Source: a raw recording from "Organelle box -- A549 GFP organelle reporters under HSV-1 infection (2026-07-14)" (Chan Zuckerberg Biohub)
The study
Live A549 human lung adenocarcinoma cells, each well carrying one GFP-tagged organelle marker, were left uninfected or infected with mCherry-tagged herpes simplex virus 1 (HSV-1) at MOI 3 and imaged on a spinning-disk confocal every 3 h.

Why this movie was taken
It is one uninfected control field (well B4) of 18 for this marker, the comparison for 32 infected fields. Nobody chose it for what it shows, and it may be uneventful. Four panels show the same field: top left, GFP-tagged MAP1LC3B (a marker for autophagosomes), a maximum projection that may not span the cells' whole depth; top right, label-free phase, one plane; bottom left, the virus's mCherry channel, one plane (no virus was added to this well); bottom right, Hoechst (DNA), one plane. There are 7 frames, at 0, 3, 6, 9, 12, 15 and 18 h after virus was added to the infected wells; 0.351 µm per pixel. Cells can move, divide or detach unseen between frames. Fluorescence is reduced in size and shown at fixed contrast with gamma 0.7; the brightest parts can saturate. Bleaching, drift and focus were not corrected.

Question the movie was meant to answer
Without virus, do the amount and distribution of the MAP1LC3B signal, cell shape, cell number and nuclei change over 18 h, and if so how?

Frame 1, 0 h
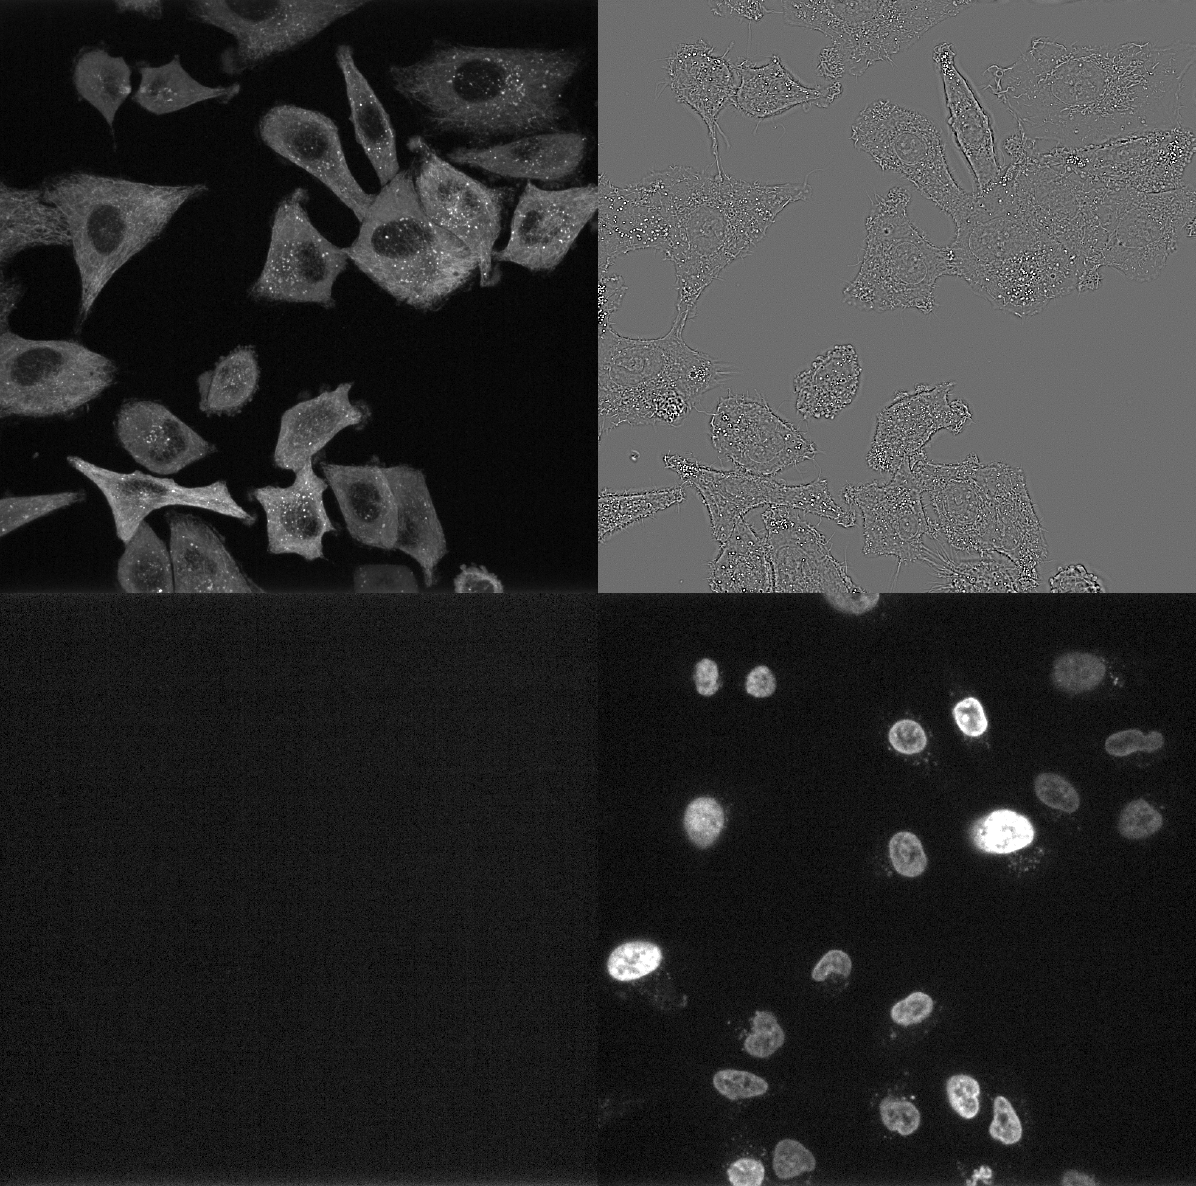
These A549 cells are at basal autophagy: most of their GFP-MAP1LC3B lies outside autophagosomes, as a diffuse cytosolic pool and, in many spread cells, along fine filaments that are probably microtubules, which LC3 is known to bind (PMC2843706). In general, LC3B is cleaved and conjugated to phosphatidylethanolamine on growing autophagosomes, gathering into puncta. Fusion with acidic lysosomes then degrades the cargo and quenches GFP, so puncta number reflects formation minus clearance, not flux. HSV-1 can interfere, partly through ICP34.5 binding Beclin 1, though the effect depends on cell type (PMC9655901); this uninfected well shows what growth, crowding and repeated imaging do on their own.

The roughly two dozen cells are sparse, spread or spindle-shaped, with open substrate to migrate and divide into. Many carry scattered puncta, often beside the nucleus; puncta load and overall level differ between cells. The mCherry channel is blank, as expected without virus.

Division is already under way. A dim cell cut by the lower edge has clumped, condensed chromatin, smooth MAP1LC3B and retraction fibres, fitting mitosis. Two small upper-left neighbours have matched small nuclei and bright MAP1LC3B foci facing each other across a narrow gap, probably late cytokinesis. The other nuclei are in interphase; their uneven Hoechst probably mixes DNA content, uptake and focus. Faint extranuclear Hoechst specks are probably dye in lysosomes, though mitochondrial DNA is possible. A blebbed cell at the lower edge may be stressed or dying.

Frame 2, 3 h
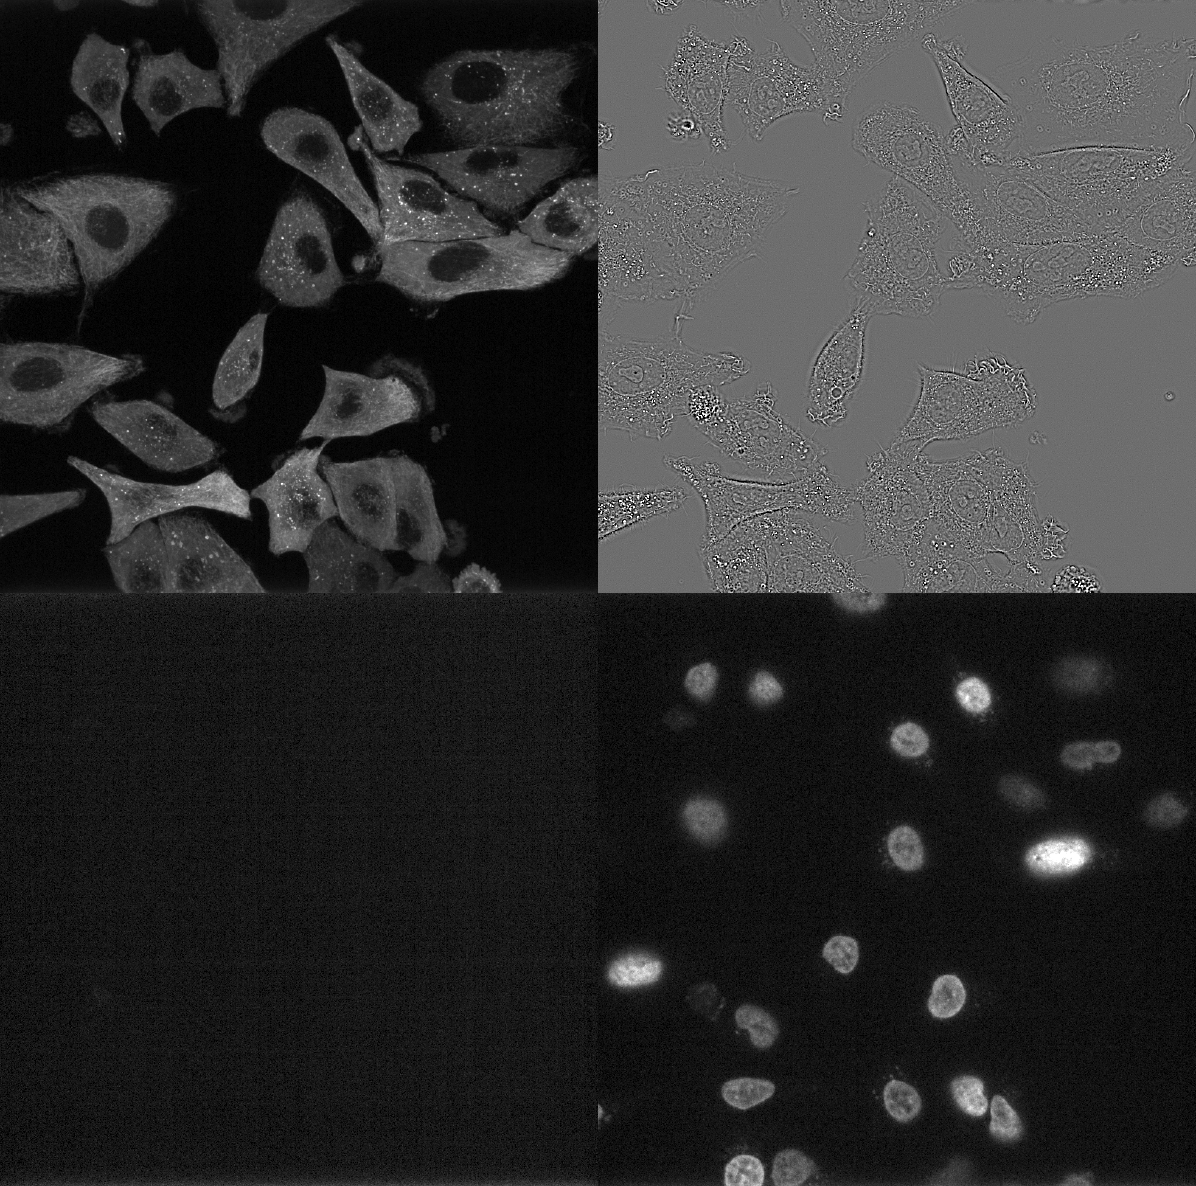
The cells are mainly migrating and respreading, and the mitosis at the lower edge has very probably finished. Two dim, flattened cells now occupy the place of the single dim mitotic cell, though the frame cuts them and their nuclei are only partly in view. No other mitosis is visible, and about 24 nuclei remain. The two upper-left daughters have flattened and their nuclei are larger, fitting nuclear expansion in early G1; their facing MAP1LC3B foci are gone, as expected once the bridge between them is resolved.

One cell in the lower centre has polarized, pushing out a ruffled front with its nucleus following, probably through Rac- and Arp2/3-driven actin assembly. The large bright-nucleus cell has elongated and shifted, while a small ruffled cell has become spindle-shaped.

MAP1LC3B stays mostly cytosolic and filamentous. The large bright-nucleus cell shows fewer puncta, perhaps through clearance, but others keep theirs, so basal autophagy shows no field-wide shift. Softer Hoechst reflects partly changed focus, so dimmer nuclei need not mean less DNA.

The blebbed lower cell remains attached. A granular body beside the large left-hand cell carries faint Hoechst and a barely visible mCherry-channel smudge, probably autofluorescent debris; some Hoechst specks I assigned to lysosomes there may belong to it.

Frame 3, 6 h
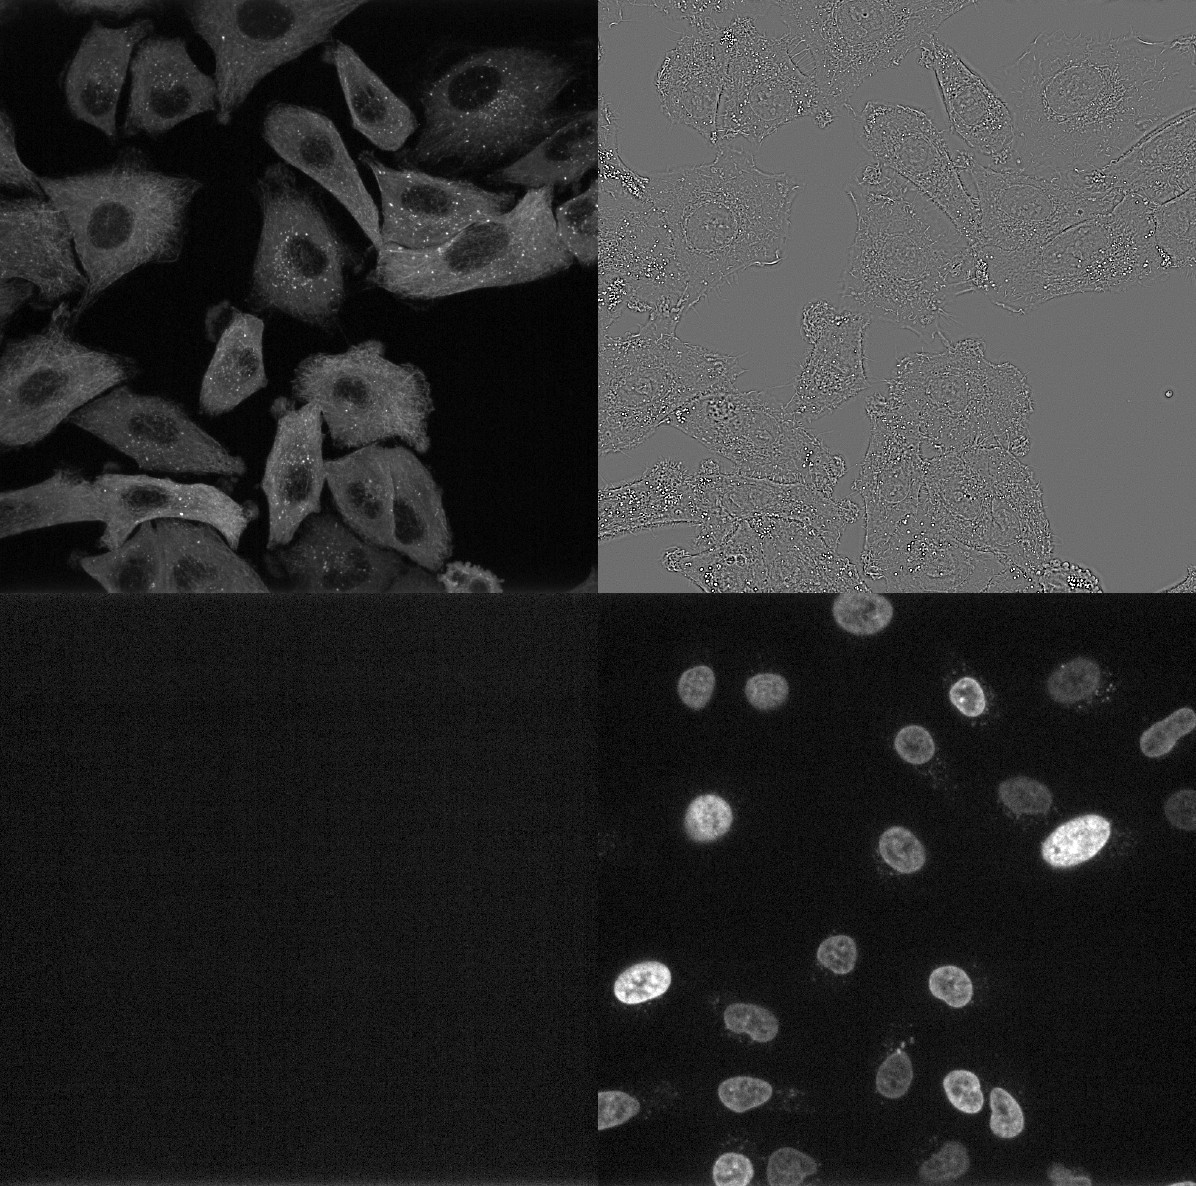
These cells keep migrating and flattening at basal autophagy, switching direction within a few hours. The ruffled lower-centre cell has lost its single front and spread into a broad, fringed sheet, so it probably now protrudes around much of its edge. The small spindle cell has moved its ruffling from one end to the other, and the cell with the constricted nucleus has shifted toward the right-hand edge. Visible nuclei remain at about 25 with no mitotic figures; one cell came further into view on the left, so edge traffic can alter counts without division.

MAP1LC3B remains mainly cytosolic. The central cell has more distinct perinuclear puncta, and the large bright-nucleus cell shows several again, which weakens sustained clearance as the explanation for its earlier drop. Dimmer cytosol in some cells could reflect thinning or bleaching.

Sharper focus restores the large left-hand cell's nucleus and reveals perinuclear Hoechst specks in many cells, favouring lysosomal dye over debris for most of them. The blebbed cell stays attached.

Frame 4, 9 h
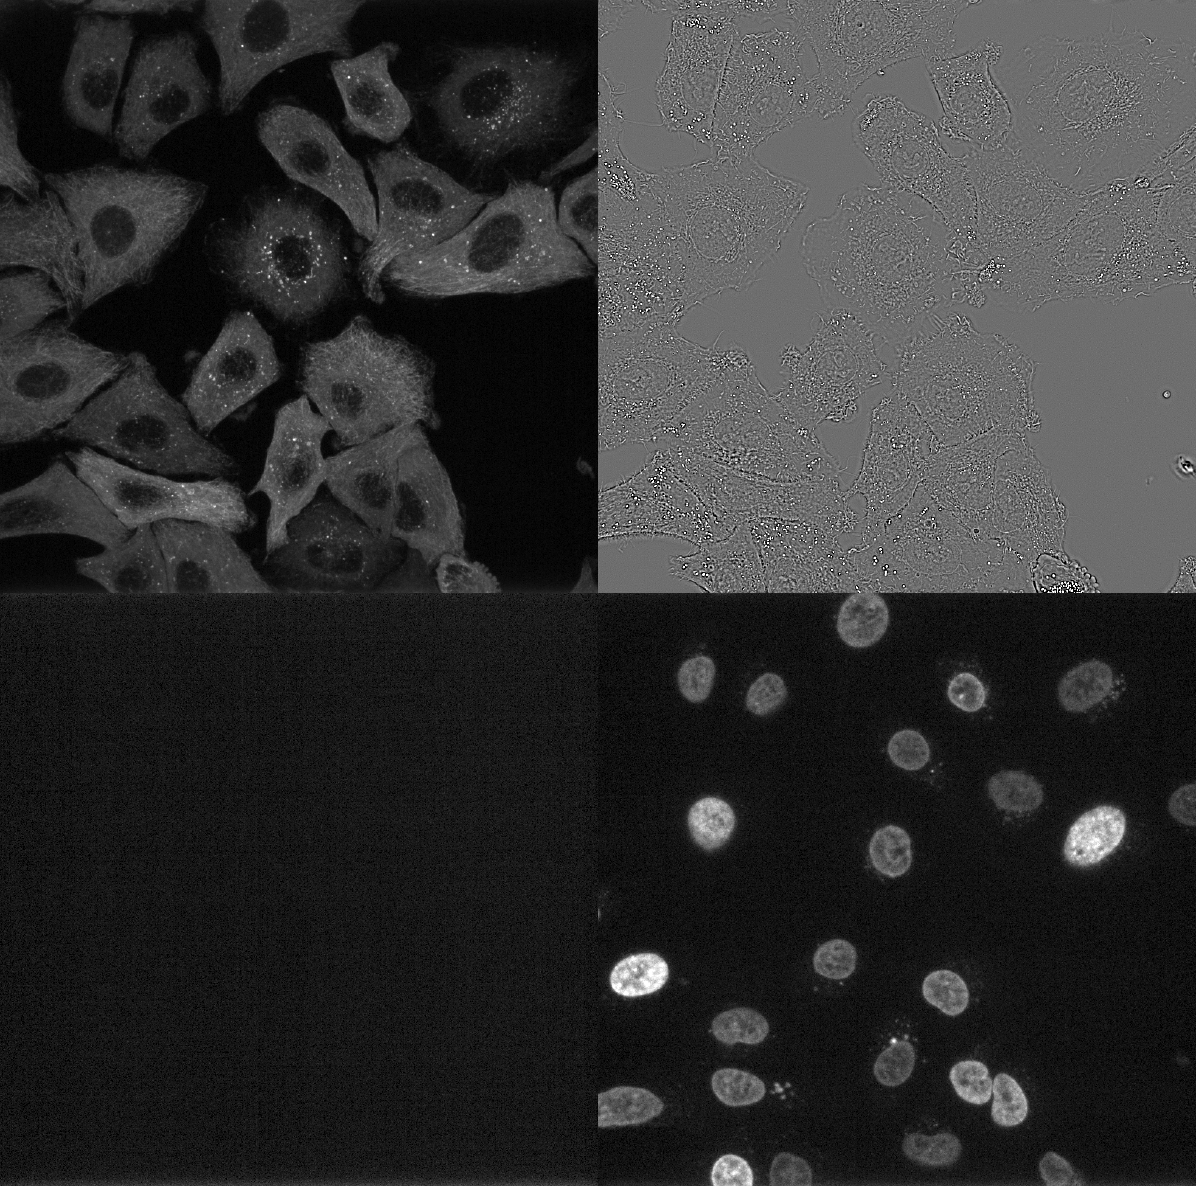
The uninfected cells keep remodelling without dividing, and MAP1LC3B changes cell by cell rather than across the field. The central cell has lost its elongated shape and spread into a broad, nearly round sheet, and its puncta now ring the nucleus, more numerous and distinct. Dynein probably carries autophagosomes inward along microtubules; thinning of the surrounding cytoplasm could also make them stand out. More formation or slower clearance could give the same picture. In the large upper-right cell, MAP1LC3B puncta and Hoechst specks gather on the same side of the nucleus, fitting a juxtanuclear autophagosome–lysosome cluster, though overlap does not show fusion.

The small spindle cell has broadened into a polygon, and its upper-right counterpart has shortened. Cells now cover about 65% of the field, against 46% at 0 h, with little change in number, so spreading rather than division has filled most of that space. About 24 nuclei remain: the constricted nucleus has left across the right edge, so the drop is not death. The blebbed lower-edge cell stays attached, and its nucleus, now further in view, is oval and intact, which weakens my suggestion that it was dying.

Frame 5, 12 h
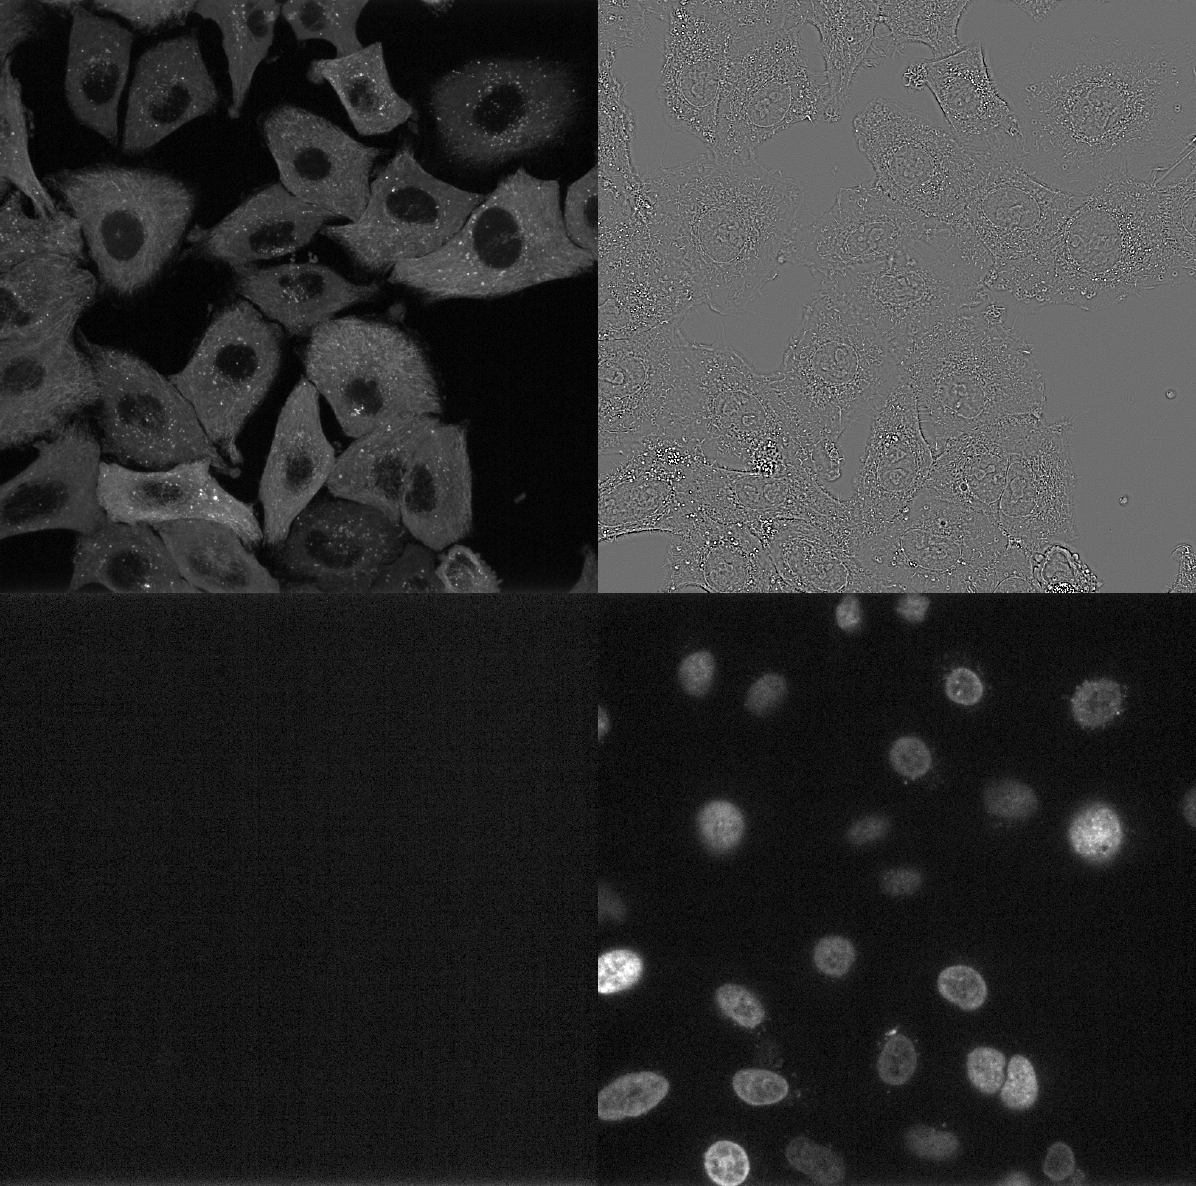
The uninfected population has very probably divided: two cells became two pairs within 3 h. Where the broad central cell lay, two smaller neighbours now sit, each with a small nucleus, and the large cell at the top edge has likewise been replaced by a pair. Mitosis fell between frames, but A549 cells can round, divide and respread in that time. Visible nuclei rise from about 24 to 29; the other gains are mostly edge arrivals. The new nuclei are dimmer, through halved DNA, focus or both.

Both central daughters carry MAP1LC3B puncta near their nuclei, probably inherited, though new formation is possible. The mother's dense ring is gone, so my 9 h reading may have described a cell preparing to divide, its thick centre gathering the puncta, rather than altered autophagy.

Elsewhere, the upper-right cell's one-sided cluster has dispersed around its nucleus, while the fringed lower-centre cell now has bright puncta beside its own. Basal autophagy therefore still varies cell by cell. The lower-edge cell remains attached.

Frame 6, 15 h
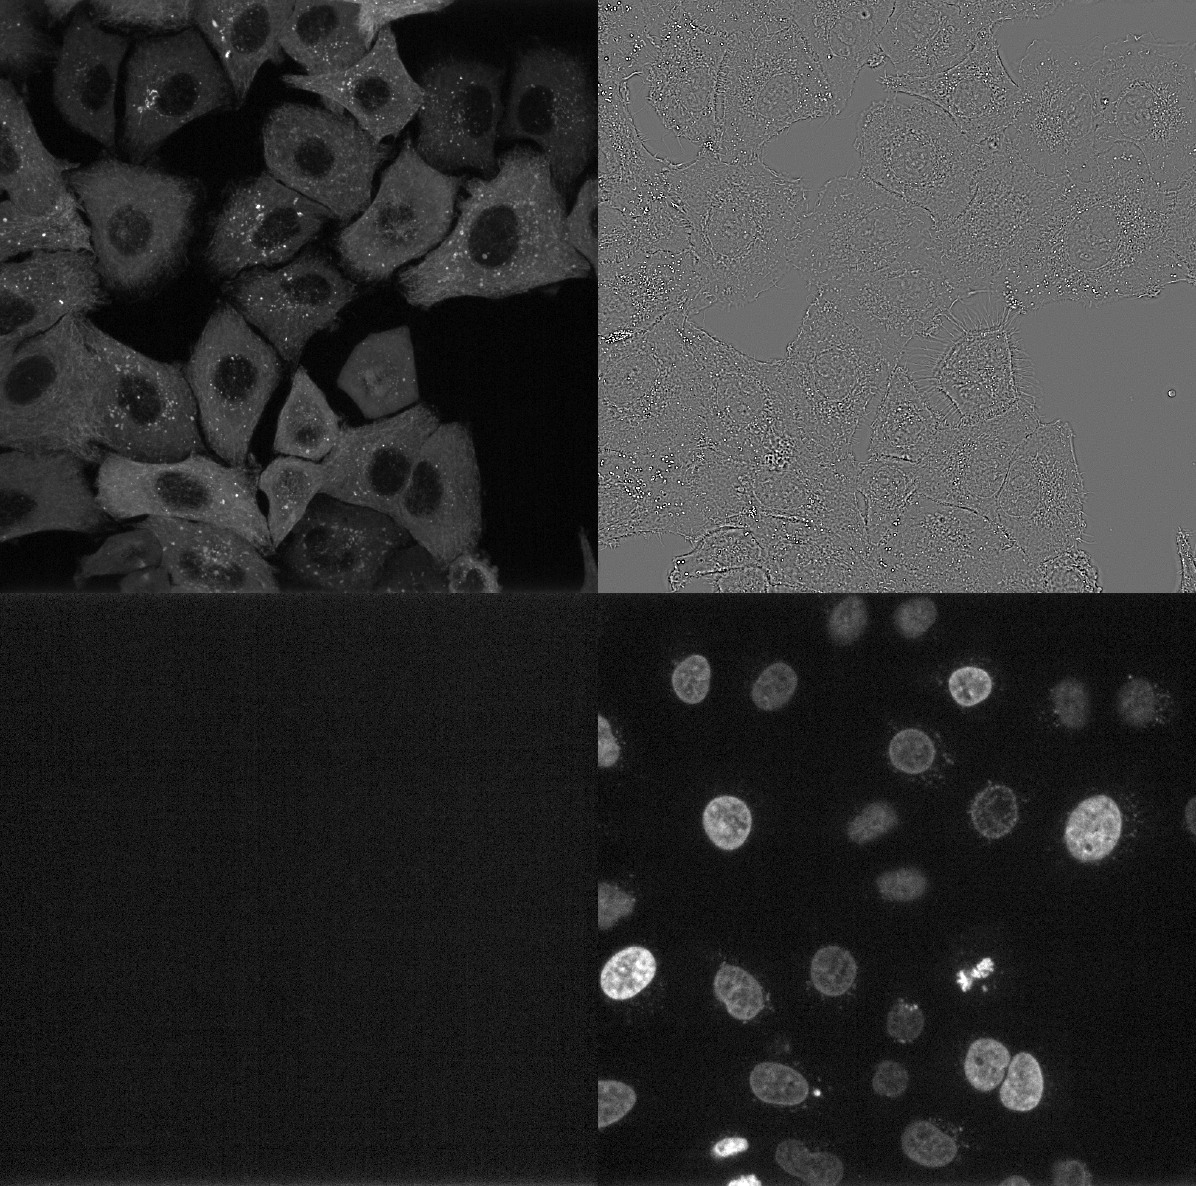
The uninfected cells are dividing at several stages at once. The fringed lower-centre cell has retracted its sheet into a compact polygon tethered by retraction fibres, and its chromatin is condensed in an irregular clump, fitting prometaphase or a not fully aligned metaphase. MAP1LC3B enters the former nuclear space because the envelope has broken down. Its filamentous texture and bright juxtanuclear puncta are gone, leaving a smooth cytoplasm with a few small puncta; the rest may have dispersed or cleared. In other cells CDK1 represses autophagosome initiation in mitosis (PMC7138195), although active mitotic flux has also been reported (PMC5129964). A faint MAP1LC3B haze around the chromosomes may mark the spindle, since LC3 can bind microtubules.

The cell just left of the large bright nucleus is probably in prophase: its chromatin lines the nuclear rim around a dim interior, and star-shaped MAP1LC3B over the nucleus fits microtubule asters at the centrosomes.

Near the lower left edge, a cell has split, its two compact, bright chromatin masses fitting late anaphase or telophase. The lower-centre spindle cell and the large upper-right cell have each become pairs with small nuclei, bringing visible nuclei to about 32.

Elsewhere, one upper-left cell has gained a tight perinuclear MAP1LC3B cluster and the upper central daughter larger puncta. The blebbed lower-edge cell persists.

